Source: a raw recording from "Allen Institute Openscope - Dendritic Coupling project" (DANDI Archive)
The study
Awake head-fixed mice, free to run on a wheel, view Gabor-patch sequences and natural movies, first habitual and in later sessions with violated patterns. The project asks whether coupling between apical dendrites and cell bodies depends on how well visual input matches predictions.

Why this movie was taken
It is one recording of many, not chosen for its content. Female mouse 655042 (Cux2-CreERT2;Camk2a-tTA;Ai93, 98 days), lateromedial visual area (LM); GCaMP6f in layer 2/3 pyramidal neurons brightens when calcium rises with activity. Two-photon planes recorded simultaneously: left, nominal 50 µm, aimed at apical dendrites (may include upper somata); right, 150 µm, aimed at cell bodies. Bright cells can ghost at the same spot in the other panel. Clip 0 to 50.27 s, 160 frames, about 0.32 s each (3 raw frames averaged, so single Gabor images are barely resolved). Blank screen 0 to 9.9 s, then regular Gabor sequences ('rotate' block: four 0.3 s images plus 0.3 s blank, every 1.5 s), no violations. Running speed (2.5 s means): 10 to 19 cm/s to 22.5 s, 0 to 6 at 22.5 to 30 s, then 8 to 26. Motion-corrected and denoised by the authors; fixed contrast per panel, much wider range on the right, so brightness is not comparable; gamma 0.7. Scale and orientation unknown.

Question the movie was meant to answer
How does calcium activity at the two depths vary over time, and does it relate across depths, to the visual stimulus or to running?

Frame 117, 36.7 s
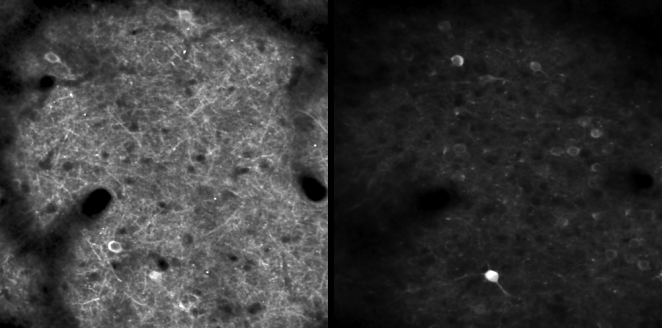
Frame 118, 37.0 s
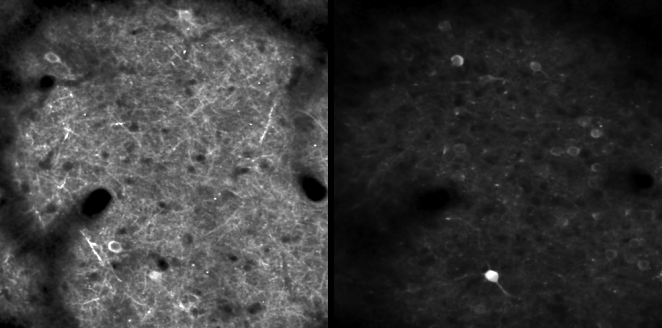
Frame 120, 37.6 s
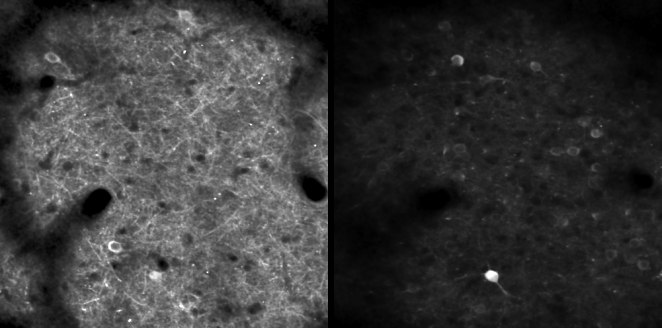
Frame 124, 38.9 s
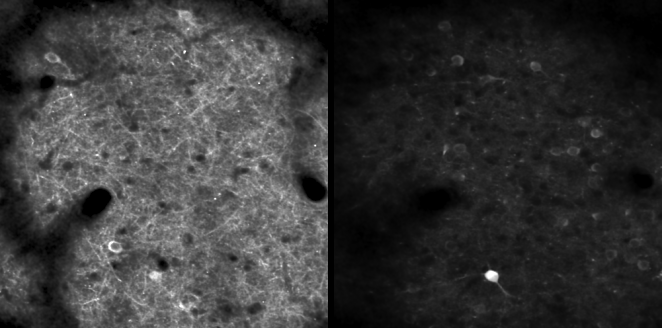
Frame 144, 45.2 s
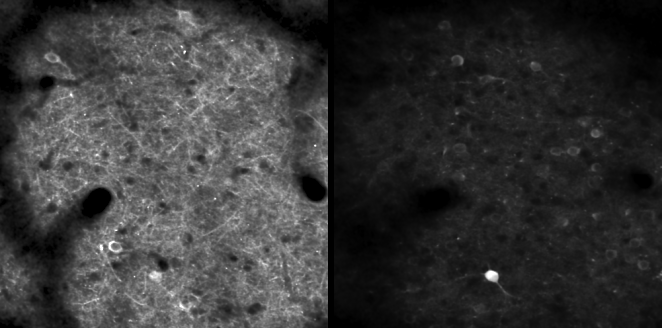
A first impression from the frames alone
The same scattered dendrite pieces light up together at 37.0 s and again at 50.3 s, which suggests one tuft or a fixed ensemble. Seen: in the close-ups, several of the pieces active at 37.0 s reappear at what look like the same places at 50.3 s. These are the oblique piece at the top, the small curved or forked piece above the vessel, the short oblique piece at the vessel margin, the straight shaft with its side branch, and (weaker at 37.0 s) the L-shaped piece near the edge. Two of them, the top oblique piece and the straight shaft, are already faintly raised together at 36.7 s. The distant straight segment across the field that joined at 37.0 s is not clearly active at 50.3 s. The notes treated these pieces as separate events. Inference: recurrence of the near set without the distant segment fits one layer 2/3 tuft that crosses the plane in fragments and is invaded by backpropagating spikes or a tuft-wide event. The distant segment would belong to other cells. A repeatedly co-driven group of cells remains possible. There are only two events, and the match was made by eye.

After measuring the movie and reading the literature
Same dendrite pieces light up twice together
In a mouse's visual cortex, seven of twelve scattered bits of dendrite that flashed together at 37 s flashed together again about 13 s later; four of them behave as parts of one nerve cell would, but whether they are one cell was not tested, and at least one of the seven also flashed apart from the rest.

Layer 2/3 pyramidal cells send branching dendrites towards the surface. One imaging plane cuts such an arbor into fragments, so a cell-wide event should appear as scattered pieces flashing together. The first reader saw such a scatter at 37.0 s and again at the clip's end.

What decides whether this is one cell could not be done: no z-stack, no full session, and none of five somata followed both events. One-cell identity is therefore untested.

What is seen is the recurrence. Of twelve pieces drawn from the first event alone, seven were strongly active again, against four at most after displacement. Six coincide within a frame, against four at most after time shifts. The count depends on threshold (eight, seven or four of twelve at z above 3, 5 or 7), and under the strictest region settings it only equals chance's maximum. Drawn in reverse, six of seven pieces from frame 160 were active at 37.0 s, but only one of ten from frame 158: the second event opens with mostly different processes. The distant segment did not return.

Could processing have made it? Movement is at most 0.1 px. Transients leave pedestals about ten frames wide on both sides, which I infer is the authors' temporal denoiser. The events are 41 frames apart, so it cannot create the recurrence, but it makes the faint rise at 36.7 s uninformative: any transient here looks so. Averaging three raw frames hides delays under 0.32 s and so inflates apparent synchrony. The excerpt cuts off the second event and limits the count to two.

Four pieces around the vessel return at 0.75-1.03 of their first amplitude and show no other event, as fragments of one cell would. An interleaved piece stayed silent the second time and another joined only then, so the tissue patch did not simply brighten. Against one tuft for the whole near set: two of its seven pieces also brighten apart, one of them with a horizontal neighbour; the L-shape returns at 1.45; distant pieces were equally synchronous at 37.0 s; correlations outside the events do not separate near from far. I put one cell for the four-piece core at 55% and several co-driven cells at 40%.

The pieces did not recur in the one same-mouse movie that could be roughly aligned. One of five other movies shows the same kind of recurrence, where a soma with its dendrites is visible.

The nearest opened paper finds sibling tuft branches in V1 layer 5 correlated at 0.92. What remains new is one untraced layer 2/3 example in LM. The record does not report it.

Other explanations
1. Two or more neighbouring cells co-driven twice (about 40%, also untested). For: pieces 1 and 3 act as a separate unit (r = 0.95 with each other, 0.77-0.79 with the core); L-shape ratio 1.45; distant pieces synchronous at 37.0 s; deep-plane spots in the same quadrant active in both events, 4 of 4 measured, which could be deeper branches of the same cell or other cells. Against: the core's similar ratios and lack of other events.
2. Chance overlap (under 2%): spatial and time-shift nulls. The time-shift null treats pieces as independent, so it excludes chance but not shared drive.
3. Motion or focus (under 2%): in-plane shift at most 0.1 px, interleaved pieces dissociate. Axial movement was not measured directly.
4. Denoiser (under 3% for recurrence): reach about 10 frames, events 41 apart.
5. Ghost from the deep plane (under 3%): patch correlations -0.12 to 0.42; the highest, the shaft, has a weak deep match at 118.
6. Stimulus or running locking: not testable with two events.

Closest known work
Nearest: PMC6974354 (opened in passages). Awake mouse V1, sparsely labelled layer 5 cells; tuft branches of one neuron in one plane correlate at r = 0.92 and about 3% of transients are branch-specific. Same: separate branches in one plane light up together repeatedly. Differs: layer 5, V1, traced cells, many events. Left as new here: only an untraced example in layer 2/3 of LM, n = 2 events.
PMC7001879 (opened in passages): barrel cortex tufts including Cux2 layer 2/3; covariance segmentation, extents over 100 um read as global spikes or backpropagation, with the caveat that one factor may be two synchronized neurons. Same logic and ambiguity.
PMC10192216 (opened in passages): layer 2/3 dendrite ROIs in V1; about 0.01% of pairs correlate above 0.8. Differs: no individual recurrence described.
PMC10860604 (opened in passages): analysis of the same V1 data.
PMC11677229 (not opened, abstract start only): tuft-wide spikes in layer 5 during learning.

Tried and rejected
Rejected as causes of the recurrence: motion, saturation, chance, denoiser carry-over, ghosting. Soma search: 3 shallow and 2 deep somata do not follow both events. Deep-plane haze is above z = 4 only at 158-160, not at 118, so not a shared driver. Residual correlations outside the events do not separate groups. Following the pieces in same-mouse movies: approximate in one, failed in the other. The reverse test from frame 158 came out negative (1 of 10).

